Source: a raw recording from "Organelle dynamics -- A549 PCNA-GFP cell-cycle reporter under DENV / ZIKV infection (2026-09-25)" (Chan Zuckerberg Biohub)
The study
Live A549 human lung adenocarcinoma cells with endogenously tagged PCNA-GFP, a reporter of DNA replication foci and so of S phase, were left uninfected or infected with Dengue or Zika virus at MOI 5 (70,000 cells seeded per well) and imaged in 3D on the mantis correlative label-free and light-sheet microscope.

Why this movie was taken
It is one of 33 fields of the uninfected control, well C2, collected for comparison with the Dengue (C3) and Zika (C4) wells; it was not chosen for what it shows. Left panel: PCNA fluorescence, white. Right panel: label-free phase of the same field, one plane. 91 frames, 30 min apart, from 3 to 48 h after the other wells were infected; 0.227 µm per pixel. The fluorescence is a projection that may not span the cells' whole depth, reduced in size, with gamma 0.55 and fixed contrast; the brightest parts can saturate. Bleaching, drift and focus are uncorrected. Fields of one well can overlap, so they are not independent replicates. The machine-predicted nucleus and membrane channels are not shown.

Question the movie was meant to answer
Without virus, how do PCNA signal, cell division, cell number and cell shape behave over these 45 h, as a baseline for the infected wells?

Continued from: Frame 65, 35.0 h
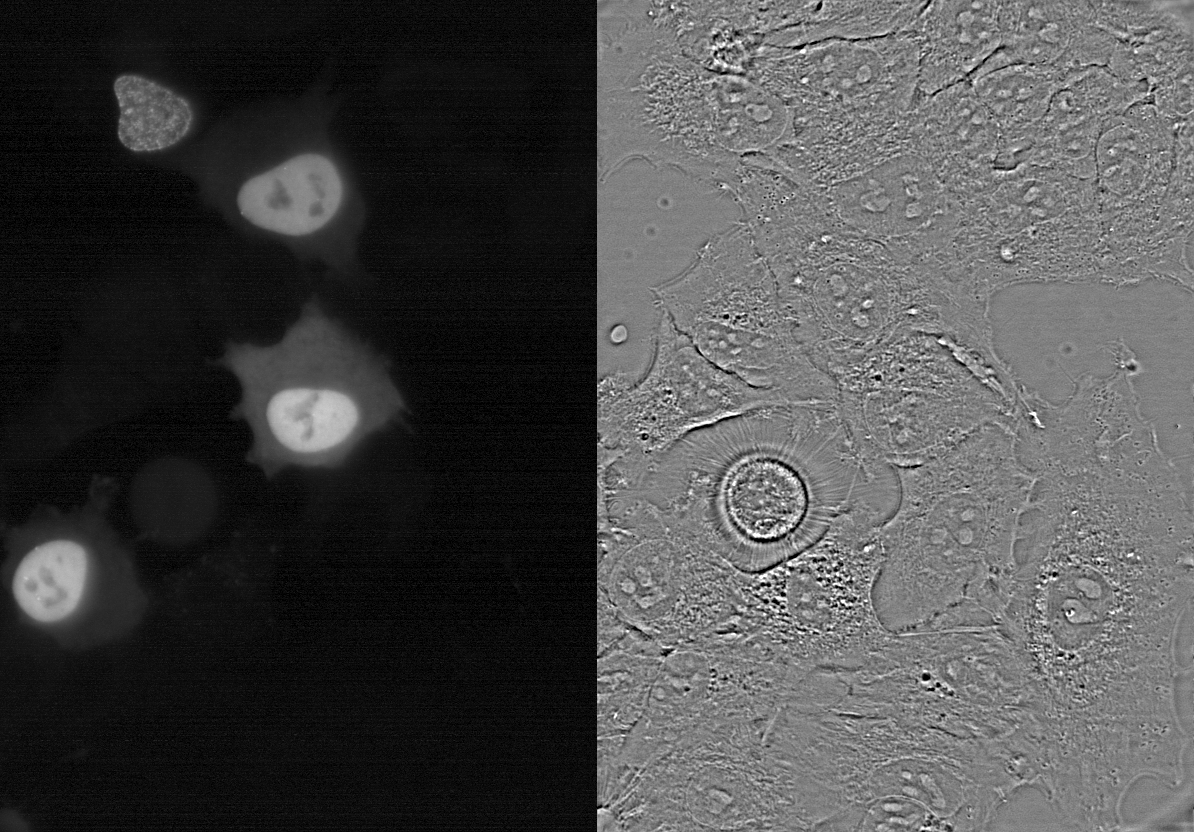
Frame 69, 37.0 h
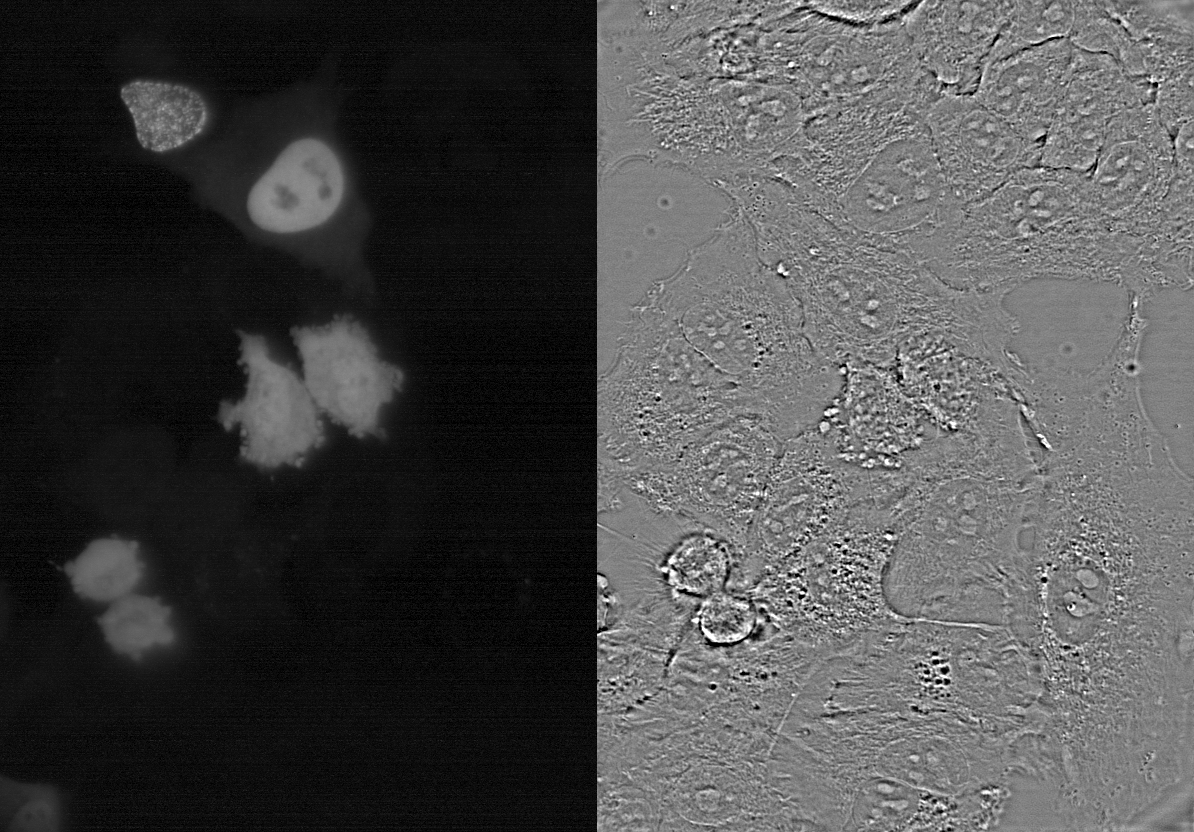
The two PCNA-positive sisters born at 10.5 h both divide, closing a full generation of about 26-26.5 h and confirming that they were in G2. In the middle cell, PCNA is still nuclear at 35.5 h and uniform through a contracted cell body at 36 h, so the envelope has opened; daughters are present by 36.5 h. The lower sister follows half an hour later, its PCNA caught spilling from a ragged nuclear remnant at 36.5 h, with two rounded daughters by 37 h. The middle cell entered S phase 1.5 h after its sister but divides 0.5 h before it; both had a G2 of about 2 h, so the order reversed during S phase. The middle daughters are already respreading with blebbing margins, PCNA only faintly concentrated in nuclei.

The weakly PCNA-positive cell rounded at 35 h splits by 35.5 h and its daughters flatten by 36 h, confirming mitosis.

The upper cell keeps its smooth nucleus and nucleoli, so its G2 probably outlasts the sisters' roughly 2 h. The lobed nucleus remains punctate, with a stronger rim, and is probably in mid S.

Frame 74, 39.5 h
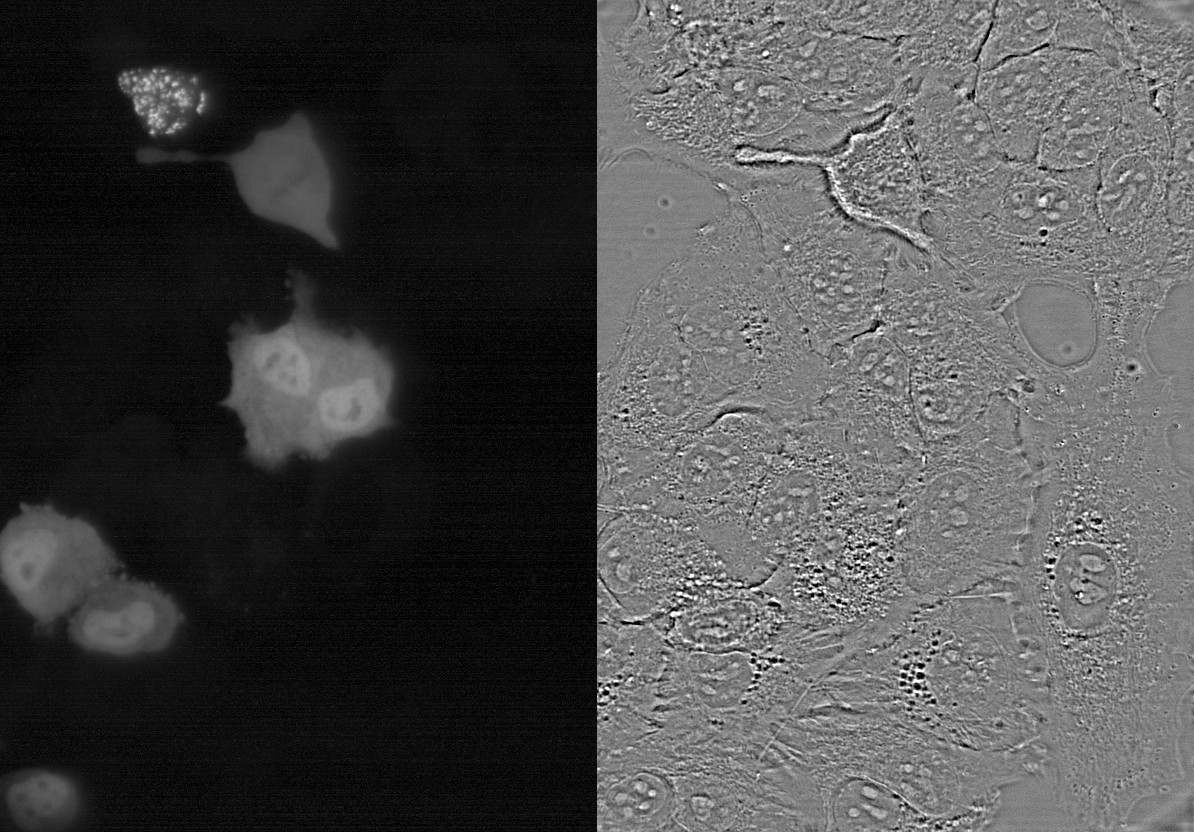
The upper PCNA-positive cell finally leaves G2 and enters mitosis. PCNA is nuclear around clear nucleoli at 39 h but evenly spread through a contracting, three-pointed cell by 39.5 h, so the envelope has become permeable. Its margins retract while long tethers stay anchored. G2 lasted about 5 h, against roughly 2 h in the lower sisters. It was born at the division completed by 13.5 h, so about 26 h later it reaches mitosis on a schedule like theirs, a longer G2 offsetting a shorter G1.

Both new sister pairs rebuild interphase nuclei: PCNA concentrates around reappearing nucleoli by 38 h and slowly gains on the cytoplasm, which still holds much of it at 39.5 h. Blebbing subsides as they flatten, and no foci form, fitting early G1.

The lobed nucleus moves into late S: its fine puncta become fewer, large, intense foci, still replicating about 15.5 h after starting, with the same late pattern the other cells showed.

An unlabelled cell beside the middle pair contracts, rounds at 38.5 h and flattens by 39 h, probably dividing.

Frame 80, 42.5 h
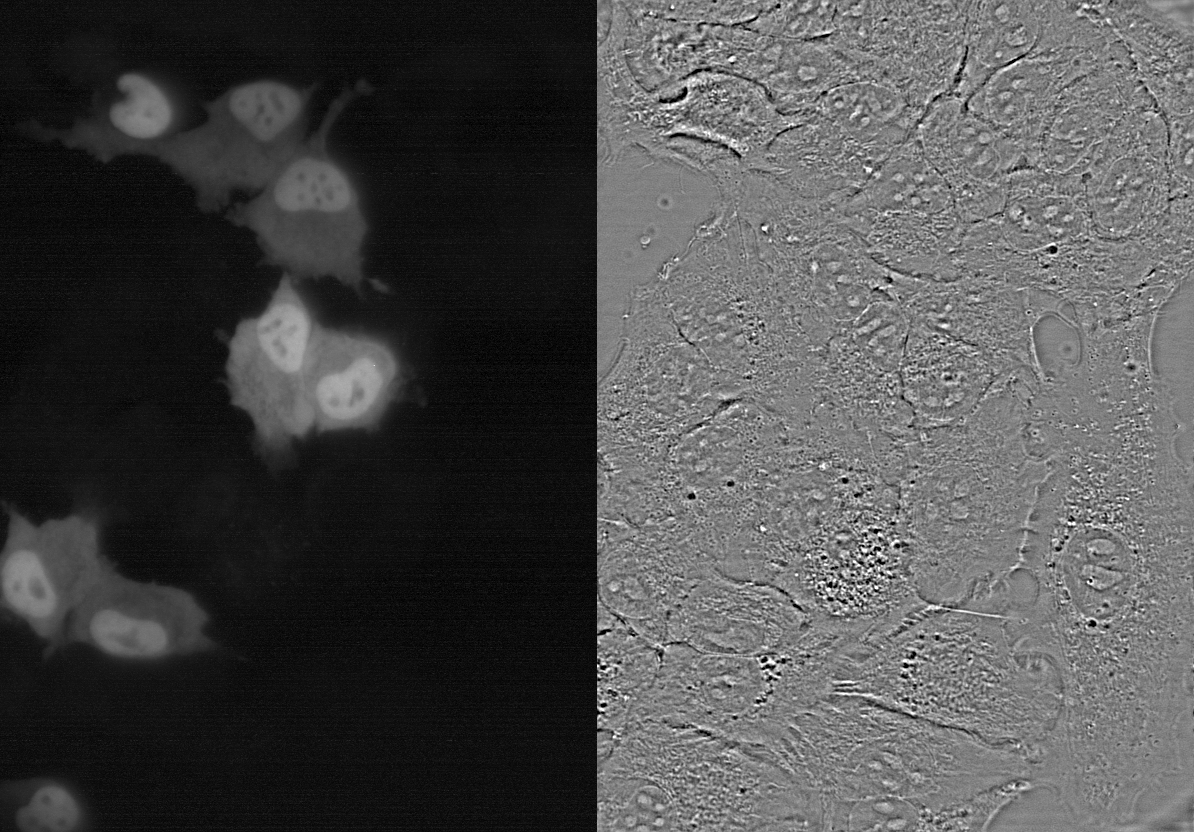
The upper PCNA-positive cell completes mitosis: it has cleaved into two by 40 h, aligned roughly between its left-behind tether and the opposite tip, as in its mother's division. Blebs cover both daughters at 40.5 h, then give way by 41 h to flat, spreading margins as the cortex probably relaxes and adhesions reform. PCNA is already gathering in their nuclei at 40.5 h, and nucleoli show by 41 h, so import resumes within about an hour, although much PCNA remains cytoplasmic.

The lobed nucleus finishes S phase: its late foci thin to scattered clusters at 40 h and are gone by 40.5 h, leaving smooth nucleoplasmic PCNA. Its S phase lasted about 16.5 h, the longest here, though only about 1-3 h beyond the others. By 42.5 h the nucleus is compact and deeply notched with faint nucleoli, while the cell contracts. It may be nearing mitosis after a G2 of about 2 h, but PCNA is still nuclear.

The older sister pairs gain nuclear PCNA without foci, fitting continued G1.

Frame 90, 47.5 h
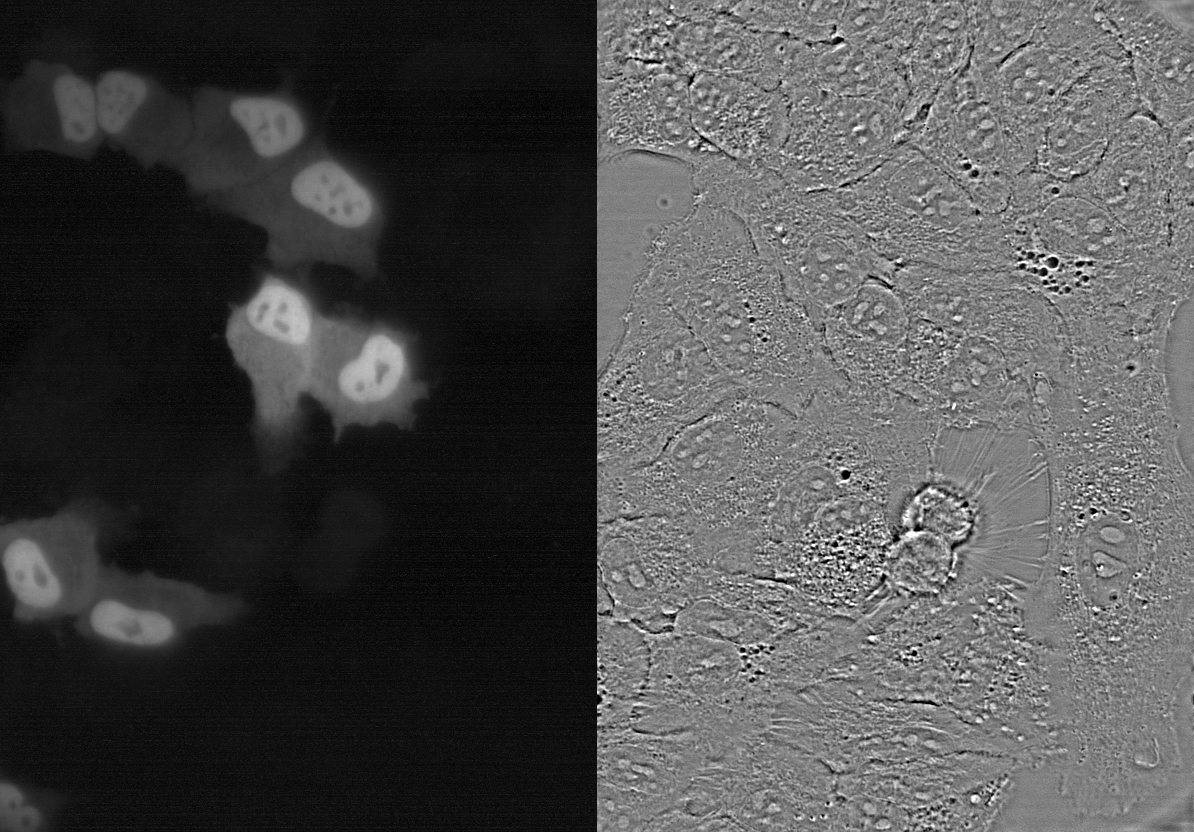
The lobed PCNA-positive cell divides, so its deeply notched nucleus was indeed close to mitosis. PCNA fills the whole cell at 43 h and two daughters are present by 43.5 h, giving a G2 of about 2.5-3 h. Nuclei re-form faintly by 44 h and show nucleoli by 45 h as PCNA is re-imported. All four tracked cells have now completed a cycle. This one took about 30 h, against about 26.5 h in its sister: its G1 was some 4.5 h longer and its S phase slightly longer, only partly offset by a shorter G2.

The middle and lower sister pairs, now 10.5-11 h past division, still lack foci. Their G1 has slightly outlasted the parents' 9-10.5 h, perhaps because crowding slows S-phase entry, though variation alone could explain it.

Untagged or barely tagged cells keep dividing. In the lower part of the sheet one rounds on retraction fibres at 43 h and is blebbing and flat by 43.5 h, and another follows at 44.5 and 45 h. A third, flat at 47 h, is a rounded pair by 47.5 h, probably finishing mitosis, with retraction fibres spanning its vacated footprint. Neighbours close the small gap between the islands, so the sheet is more continuous.

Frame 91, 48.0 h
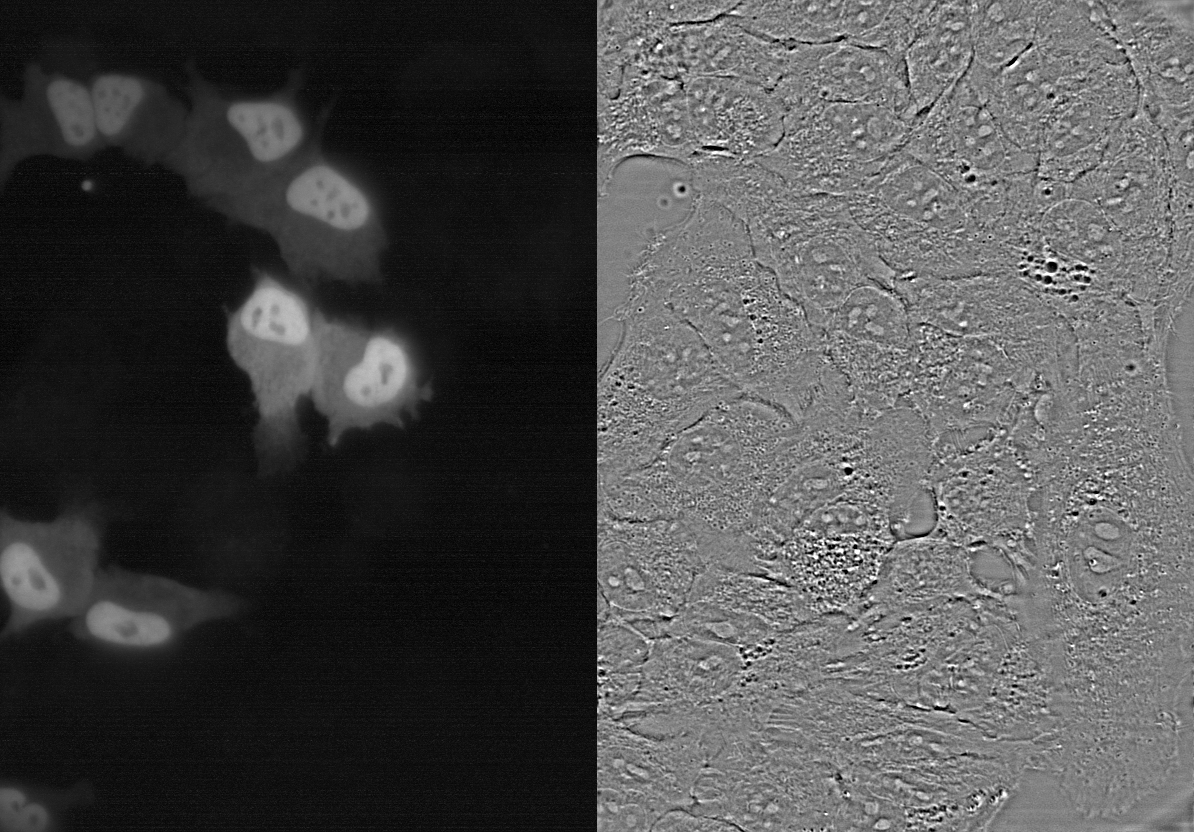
The newly divided cells rebuild their adhesions fast: the pair that was rounded at 47.5 h is flat by 48.0 h, with granular cytoplasm covering most of the fan-shaped footprint and only small bare pockets left between neighbours. The retraction fibres probably kept adhesion sites in place, giving the daughters tracks along which to respread and so restore the sheet within half an hour; in other cells such fibres preserve a memory of the interphase shape (PMC7614879). A faint diffuse PCNA-channel glow over the rounded pair is lost as they flatten, probably because thin cells stack less weak signal or autofluorescence.

All eight tracked daughters keep smooth nuclei around dark nucleoli, with PCNA still in the cytoplasm, most of all in the middle pair, and no foci, so none has visibly begun S phase. The oldest pairs are now 11-11.5 h past division, making their G1 longer than their parents' 9-10.5 h by a small but growing margin.

The uninfected baseline is therefore asynchronous but steady cycling, about 26-27 h in three tracked cells and 30 h in the fourth, within a tightening sheet.

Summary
PCNA reports the replication cycle through its location: diffuse around dark nucleoli in G1 and G2, in foci when clamps load on replicating DNA, and spread through the cell when the nuclear envelope opens. Two cells replicating at 3.0 h finished by about 8.5 and 11 h and divided at 10.5 and 13-13.5 h. Both sister pairs can be followed without a break. The lower sisters entered S phase at 19.5 and 21 h, the upper sisters at 19.5 and 24 h. Fine foci coarsened into late clusters, which cleared by 34.5-35 h in three cells and 40.5 h in the lobed one. These cells divided at 36.5, 37, 40 and 43.5 h, leaving eight daughters in apparent G1 at 48.0 h. Dividing cells rounded on retraction fibres, blebbed, then respread. Cells without strong PCNA signal divided throughout: rounded pairs are clear at 4.0, 6.5, 29.5, 35.5 and 47.5 h, and about a dozen more rounded and promptly reflattened. Spreading, migration and division raised the visibly covered area from roughly 40% to 85%, turning two islands into a nearly continuous sheet.

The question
The movie answers partly. Uninfected cells cycle asynchronously. The lower sisters took 26-26.5 h, with G1 of 9-10.5 h, S of 13.5-15.5 h and G2 near 2 h. The upper sisters took about 26.5 and 30 h, with G1 of about 6 and 10.5 h, S of about 15 and 16.5 h and G2 of about 5 and 3 h. The frames at 15.5 h (G1), 30.0 h (S), 39.5 h (mitosis, late S and early G1) and 48.0 h (G1) show the PCNA states. Cells flatten into a tightening sheet and round briefly for mitosis. Cell number rises, but migration across the field edge and the many weakly labelled cells prevent a reliable growth rate. One rounded cell probably died around 13-14.5 h. A single field cannot give the well's variation.

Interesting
First, sisters diverge, and not in a fixed order. The middle sister began S phase 1.5 h after the lower one but divided 0.5 h before it, and the upper cell paired a short G1 with a long G2. This looks like compensation, but in other human lines phase lengths were statistically independent within a cell (PMC6423720), so chance is a fair explanation with four cells. Tracking many sister pairs with a CDK2 sensor and cell-volume measurements would test it.

Second, the lobed cell had the longest cycle. It left G1 about 4.5 h after its sister, and its S phase of about 16.5 h was 1-3 h longer than the others'. Its intense late foci (39.5 h) are not unusual, because the other cells showed the same pattern at 33.5 h. Mild replication stress is possible, as are ploidy, light exposure, the tag or ordinary variation; the timing is fairly secure, the cause unknown. γH2AX staining, DNA-fibre assays, untagged EdU timing and lower light doses would separate these.

Third, high cytoplasmic PCNA runs in one branch. At 48.0 h nuclei of the middle pair are only about 2-2.6 times as bright as the surrounding cytoplasm, against about 4 in other daughters of equal or younger age, and their mother already stood out at 30.0 and 35.0 h. Time since mitosis therefore does not explain it; higher expression, poor import, cleaved GFP or cell thickness could. The observation is solid, its meaning uncertain. Fractionation with PCNA and GFP blots, plus nuclear FRAP, would test it.

